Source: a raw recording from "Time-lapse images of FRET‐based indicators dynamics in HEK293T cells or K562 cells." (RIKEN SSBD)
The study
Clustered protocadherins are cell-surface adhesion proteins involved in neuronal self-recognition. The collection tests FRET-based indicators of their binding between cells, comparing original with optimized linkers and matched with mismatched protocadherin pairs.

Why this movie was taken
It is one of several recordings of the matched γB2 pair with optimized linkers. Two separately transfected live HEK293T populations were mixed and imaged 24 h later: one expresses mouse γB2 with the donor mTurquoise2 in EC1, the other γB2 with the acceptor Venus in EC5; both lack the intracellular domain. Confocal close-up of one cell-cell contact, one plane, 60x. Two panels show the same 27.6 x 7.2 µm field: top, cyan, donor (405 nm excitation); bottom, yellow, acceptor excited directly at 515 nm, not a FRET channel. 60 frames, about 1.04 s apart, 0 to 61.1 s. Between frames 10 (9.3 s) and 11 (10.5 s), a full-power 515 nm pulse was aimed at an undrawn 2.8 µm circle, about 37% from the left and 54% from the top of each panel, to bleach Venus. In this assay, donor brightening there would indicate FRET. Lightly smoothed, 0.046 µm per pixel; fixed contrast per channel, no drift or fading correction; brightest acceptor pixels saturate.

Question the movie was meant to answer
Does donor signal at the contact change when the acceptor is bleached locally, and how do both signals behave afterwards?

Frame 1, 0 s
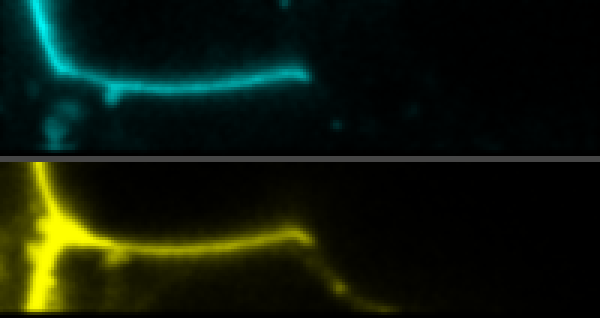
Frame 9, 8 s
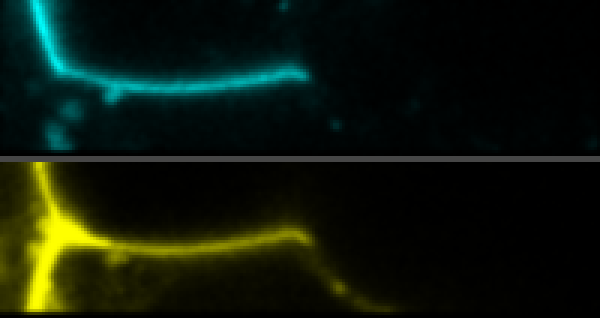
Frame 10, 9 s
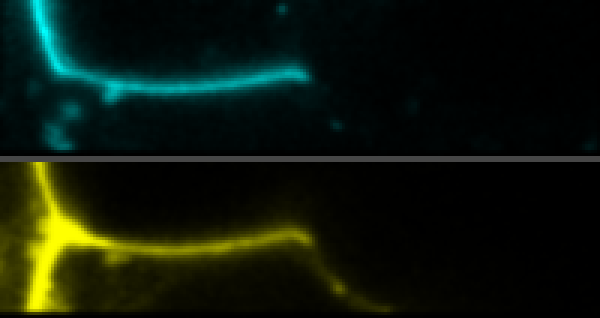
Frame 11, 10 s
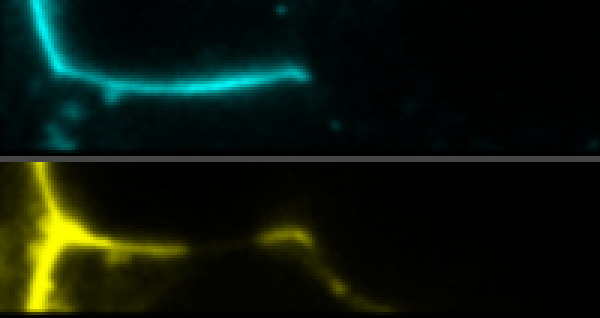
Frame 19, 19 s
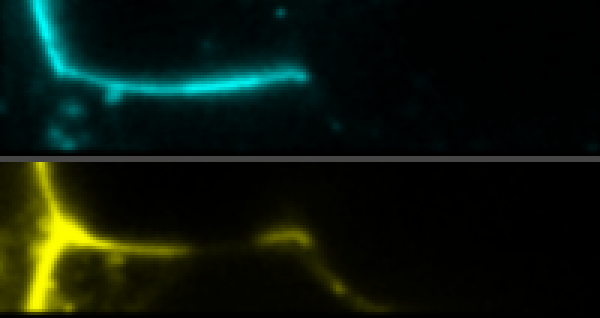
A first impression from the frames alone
Donor-bright, Venus-poor bodies on the acceptor side may be acidified endosomes that took up γB2 from the neighbour. The spur under the contact starts with both labels. Its Venus fades to nearly nothing by about 39-47 s, while Venus on the adjoining contact remains visible and a bright donor bud sits at the same place without matching Venus. Venus loses fluorescence in mildly acidic compartments, whereas mTurquoise2 is very acid resistant, so an endosome holding both proteins could look donor-only. That would make these bodies candidates for trans-endocytosis, in which the acceptor cell swallows bound donor γB2 with its own. The frames show only the label mismatch; acidification and uptake are guesses. A donor-cell protrusion entering an infolding, or the spur leaving focus as a separate donor vesicle arrives, are simpler alternatives.

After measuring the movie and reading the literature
Donor-only body visits and leaves a cell contact
In one movie, one small body carrying almost only the donor-labelled adhesion protein moves within the acceptor cell's outline, sits at the cell contact for about nine seconds and leaves, while the nearby spur that seemed to lose only its yellow label loses both labels in step once ordinary fading is removed.

What cannot be tested comes first: one optical plane, no pH manipulation, no endosome marker and no surface quencher mean that neither uptake nor acidification can be shown. The single test available, whether the spur loses Venus selectively, came out against the claim.

The first reader saw a spur under the γB2 contact lose Venus while a donor-bright bud stayed at the same place. These are two structures. The spur starts with both labels. Its raw Venus does fall faster than its raw donor (to 0.22 and 0.44 of the start by frames 49-53), but so does Venus along the whole contact. Once divided by that contact, the two labels fall together: 0.58 donor and 0.66 Venus in frames 31-34, 0.38 and 0.37 in frames 49-53. Three of four window choices agree and one is noisy; the same measure drops from 1.13 to 0.07 at the bleached segment, so it can see real Venus loss. Acid should spare mTurquoise2 (pKa 3.1). A membrane fold that retracts or leaves focus fits better.

The bud is a different object. A donor body rests about 2 µm away for 32 frames, moves to the spur by frame 40 at about 0.24 µm/s, sits there until frame 47 and leaves, uncovering a dim stub. Its Venus is about a tenth of a contact-like mixture or less, before and after the visit. This was so at frame 1, so neither the bleach nor an event in the movie made it. It ends about 2.4 times brighter while other donor structures do not; an axial shift of the body alone is likely.

What it is remains open. It lies within the acceptor outline and looks detached. Yet through a wide pinhole, a donor process above or below the acceptor cell would look the same, and donor-only bodies are common on donor-rich sides. Donor-only uptake and an acidified endosome with both proteins also fit. None of five other movies gives a clear repeat; the faint candidates in other4 lie in Venus haze too bright to judge.

The text read of the source paper measures FRET only in the bleached spot and mentions no such bodies. Gehne et al. showed acid loss and bafilomycin rescue of YFP for claudin-5 taken from neighbours; Sakurai et al. reported one-colour vesicles in VE-cadherin trans-endocytosis. A protocadherin example would be a new case of a known kind, and this movie offers one body as a lead.

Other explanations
1) Donor-cell process or vesicle above or below the acceptor cell in one thick optical plane (about 35%). For: single plane, 300 µm pinhole, similar donor-only bodies on donor-rich sides, a donor bridge between body and spur at frames 35-36. Against: no connection seen in plane at rest or after departure; donor haze (14 there, 9 donor interior, 2 outside) is inconclusive.
2) Acidified trans-endosome holding both proteins (about 25%). For: both tags sit in the ectodomain and would share the lumen; precedents exist. Against: spur loss not selective; no Venus-to-dark transition in the body; no repeat in 5 movies.
3) Uptake of donor-only membrane or extracellular vesicle, no quenching (about 25%): fits equally, untested.
4) Other, including autofluorescence (about 15%): no unlabelled control.
5) Selective acid quenching in the spur itself (under 10%): against a check, with the noisy fourth analysis the only partial support.
6) Bleaching as the cause: the body's mismatch precedes the pulse. For the spur, general and spreading fading explains why raw Venus falls faster than raw donor.
Brightening of the body: axial shift (favoured), gained donor, or lost FRET; the reported mean FRET of 27% predicts at most 1.4-fold against about 2.4-fold seen.

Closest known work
Nearest: PMC5557494 (Gehne 2017, opened). mTurquoise2- and YFP-claudin-5 in co-culture: neighbour-derived claudin enters double-membrane vesicles, internalised YFP is lost to acid and rescued by bafilomycin. Same: colour pair, co-culture, pH logic. Differs: claudin; only the neighbour's tag faces the lumen, whereas both γB2 ectodomain tags would.
PMC3946293 (Sakurai 2014, opened): homophilic VE-cadherin trans-endocytosis; vesicles often show only the neighbour's colour, acid sensitivity of GFP offered as speculation. Differs: protein, C-terminal tags, cells.
PMC10544333 and PMC4660814 (opened in part): protocadherin endolysosomal traffic depends on cytoplasmic sequence absent here; no cell-to-cell transfer in the passages read.
PMC6508812 (opened in part): mTurquoise2 pKa 3.1. Venus's acid sensitivity is established knowledge.
Left as new, if real: only the protein (γB2 without its cytoplasmic domain) and the return visit to the contact. No protocadherin trans-endocytosis paper appeared in the searches.

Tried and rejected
Selective Venus loss in the spur: rejected after dividing by the adjoining contact, with a positive control; raw traces and one noisy window go partly against this. Spur and bud as one structure: rejected by tracking. A Venus ring around the body: none resolved in aligned averages; two faint Venus dots at frame 36 were too weak to use. Transfer of spur material: window totals are about 54,000 before, 58,000-62,000 during and 73,000 after the visit, so transfer alone cannot explain the brightening. Gaussian-fit integrals were unstable and replaced by aperture sums.
Could processing have produced it? Smoothing and threefold enlargement blur spur, contact and body together, so touching cannot be told from fusion. The thick single-plane image could place a body from above or below inside the outline. Averaging did not create the mismatch, which is visible in single frames.

